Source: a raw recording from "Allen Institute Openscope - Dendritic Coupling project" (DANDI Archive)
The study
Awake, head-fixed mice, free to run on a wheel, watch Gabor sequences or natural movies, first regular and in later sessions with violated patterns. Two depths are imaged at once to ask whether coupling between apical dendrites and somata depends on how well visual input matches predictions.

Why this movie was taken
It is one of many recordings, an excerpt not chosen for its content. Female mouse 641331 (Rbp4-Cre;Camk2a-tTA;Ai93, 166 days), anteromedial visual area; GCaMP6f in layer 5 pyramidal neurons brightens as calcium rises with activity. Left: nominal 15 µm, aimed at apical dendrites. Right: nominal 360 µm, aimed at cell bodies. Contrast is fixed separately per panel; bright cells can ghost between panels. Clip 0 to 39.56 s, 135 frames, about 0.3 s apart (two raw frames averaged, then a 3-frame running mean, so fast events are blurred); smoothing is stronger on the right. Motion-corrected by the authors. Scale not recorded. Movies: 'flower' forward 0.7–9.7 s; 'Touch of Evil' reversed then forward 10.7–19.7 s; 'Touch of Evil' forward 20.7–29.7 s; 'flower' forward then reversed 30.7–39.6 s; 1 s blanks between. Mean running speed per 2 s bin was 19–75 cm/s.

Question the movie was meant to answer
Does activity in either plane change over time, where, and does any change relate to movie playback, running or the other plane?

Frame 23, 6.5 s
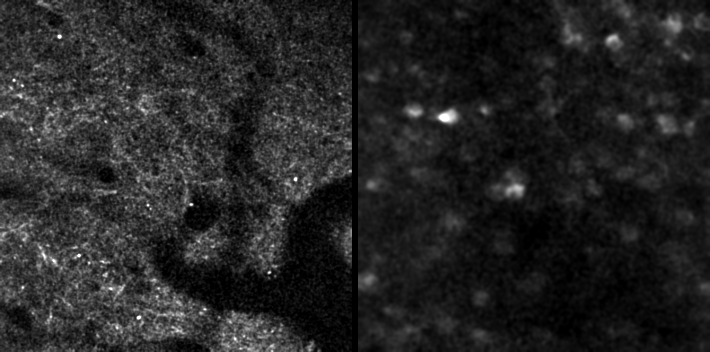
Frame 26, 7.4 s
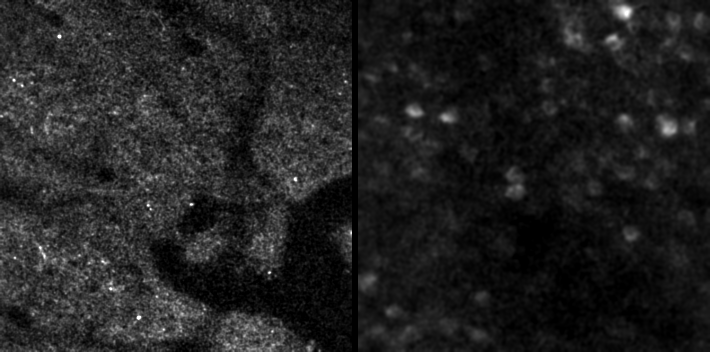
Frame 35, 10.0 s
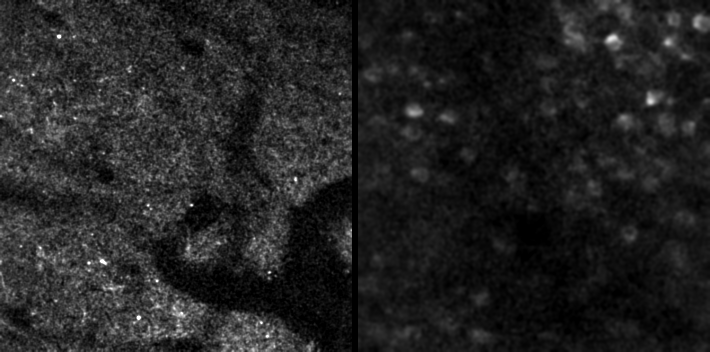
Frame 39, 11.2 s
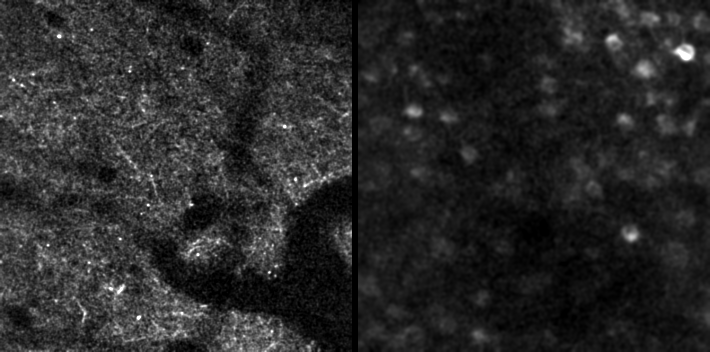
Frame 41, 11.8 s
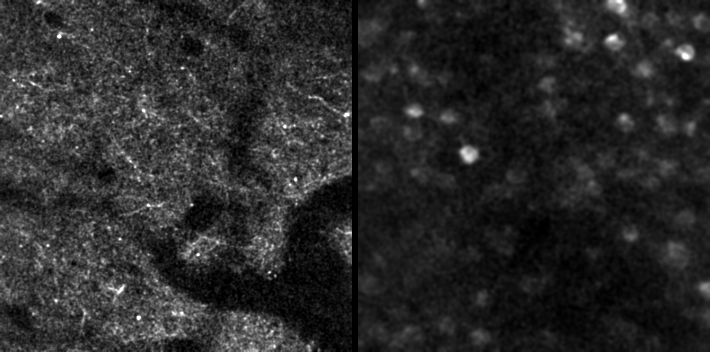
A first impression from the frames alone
Flower group fires at the same elapsed time although the second clip should have reversed by then. Frames: the group rises at 6.2-6.5 s and again at 36.0-37.2 s, about 5.5-6.5 s after each clip start and in the same order. If the second clip switched to backward play near its middle (about 35.2 s), those images should not recur at that time or in that order, whether the first or the second half was reversed. The choices seem to be a switch later than about 6.5 s into the clip, a mistaken playback label, or cells following time since onset rather than image content. The later responders near 7.4 s do not return, which would fit a switch just after the group.

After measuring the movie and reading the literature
Same cells fire at one flower-film moment
A few mouse visual-cortex cells fired 5 to 6.5 seconds into a flower film in both of its showings here, and at least two of them probably did so four days earlier too, so the likeliest reading is that the second showing had not yet reversed when they were driven, although the reversal time was not available.

Layer 5 neurons in a mouse's anteromedial visual area can fire briefly at particular moments of a film. Here five of five examined cell-body sites fire between 5 and 6.5 s into a flower film, first in a forward clip and again 30 s later in a clip labelled 'forward then reversed'. The first reader asked how this could be if the film turned round at its midpoint.

The deciding fact, when the second clip turned round, is not in the record, so the cause is untested.

The timing itself is solid. Half-rises agree within one frame, and the population match at 5-7 s, 0.64, exceeds all 500 shifted controls. Among unselected strong cells, 4 of 6 in this window return, against 1.7 by chance. There is no drift or splice. The three-frame mean blurs events by about 0.6 s and can hide fine order, but cannot create events 30 s apart. The excerpt supplies only one trial of each kind.

Two results favour film content over elapsed time. The same mouse, four days earlier, saw the flower film fully forward twice; after alignment, 2 of 5 sites fire in both clips at the same moment, so this is probably their usual forward response. And in this recording, 'Touch of Evil' reversed-then-forward resembles its forward clip delayed by 4.0 s, with no resemblance at equal elapsed time. That clip therefore did not simply mirror at its midpoint.

Several results go the other way. Cell by cell, 8 of 11 Touch of Evil events return at 4.0 s, but 6 of 11 return at equal elapsed time too and chance is 4.9; only two cells discriminate. The flower cells, apart from the ring, are not in that test. In the earlier session three of them also fired together 6.9 s into one of two 'worms' clips, so they are not exclusive to flower. The ring fires more in the other film. Another mouse showed no repeat, and a third hinted at a switch near 4 s.

I still think an image-locked response, with the turn-round at about 5 s or later, is likeliest (about 70%). None of five later responders returns, as expected, but 3 of 4 early ones fail too. A learned schedule running on after reversal gets about 10%; V1 activity at an omitted element is known (PMC10849505).

Time-locked movie episodes stable over weeks are established (PMC8397750). What is left as new is only an example in layer 5 of AM. The apparent paradox rests on an assumed switch time.

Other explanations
1. Learned schedule or prediction: the film had already reversed, yet the expected firing still came. For: same timing; familiar film; the same cells fire 6.9 s into one worms clip, not far from their 6 s flower peak. Against: absent at that time in the other worms clip and in both Touch of Evil clips (dim and central cells); the Touch of Evil population shift by 4 s. About 10%; not excluded.
2. Clip mislabelled and really fully forward. For: non-return elsewhere could be trial variability (3 of 4 early cells also fail). Against: none of five later responders returns above 23% of size. About 7%.
3. A co-firing ensemble that happened to fire at similar times. For: joint worms event at 17.7 s. Against: four of four flower clips in two sessions within about 0.3 s. About 7%.
4. Running or arousal: both events fall in 57-60 cm/s bins. Against: no event at 75 cm/s (24-26 s), r 0.23-0.31; earlier-session events at about 33 and 43 cm/s. About 3%.
5. Imaging or processing artefact: about 1%. 
6. Mirror coincidence or another playback scheme: second-half-in-place reversal would need the driving image at 6.75 s, later than the response. The V1 clip of another mouse matched full reverse at equal elapsed time from about 4 s, through few cells, so a midpoint-like switch is possible in other sessions and speaks somewhat against my reading. About 2%.

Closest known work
Nearest: PMC8397750 (opened): same - brief episodes at fixed times of a repeated movie, stable in time and variable in gain over weeks; differs - V1 layer 2/3, no reversed play. Left as new: only an example in layer 5 of AM with a partly reversed clip. 
PMC10619982 (opened): same - movie-fields in V1 and AM-PM; part of the scrambled-movie responses can be re-sorted by frame, AM-PM latency 91 ms; differs - scrambled, not reversed. 
PMC10849505 (opened): supports the rival - raised V1 activity when an expected element is omitted; differs - layer 2/3, trained simple sequences. 
PMC10860604 (opened): related programme, other stimuli. 
PMC13496207 (not opened; abstract): argues for intrinsic timing rather than prediction in ramping activity.

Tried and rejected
Flower switch time from mirror matching: late windows prefer a mirrored match (time sum about 12-12.6 s), dominated by decay of the group's own transients; not used. A common switch rule from rec_15985024: rests on few cells, and the worms comparison is ambiguous. rec_15985815 flower forward vs mixed: no match at any shift, running differed; uninformative and counted as a non-repeat. Missing late responders as proof of the switch: 3 of 4 early cells also drop out. Longer transients as proof of a turn-round: an ordinary forward trial reached 1.48 s. Touch of Evil cell-by-cell shifts of 3.8-4.4 s were taken from cells ranked by that same shift, so I replaced them by the unselected count in a check, which is weaker.

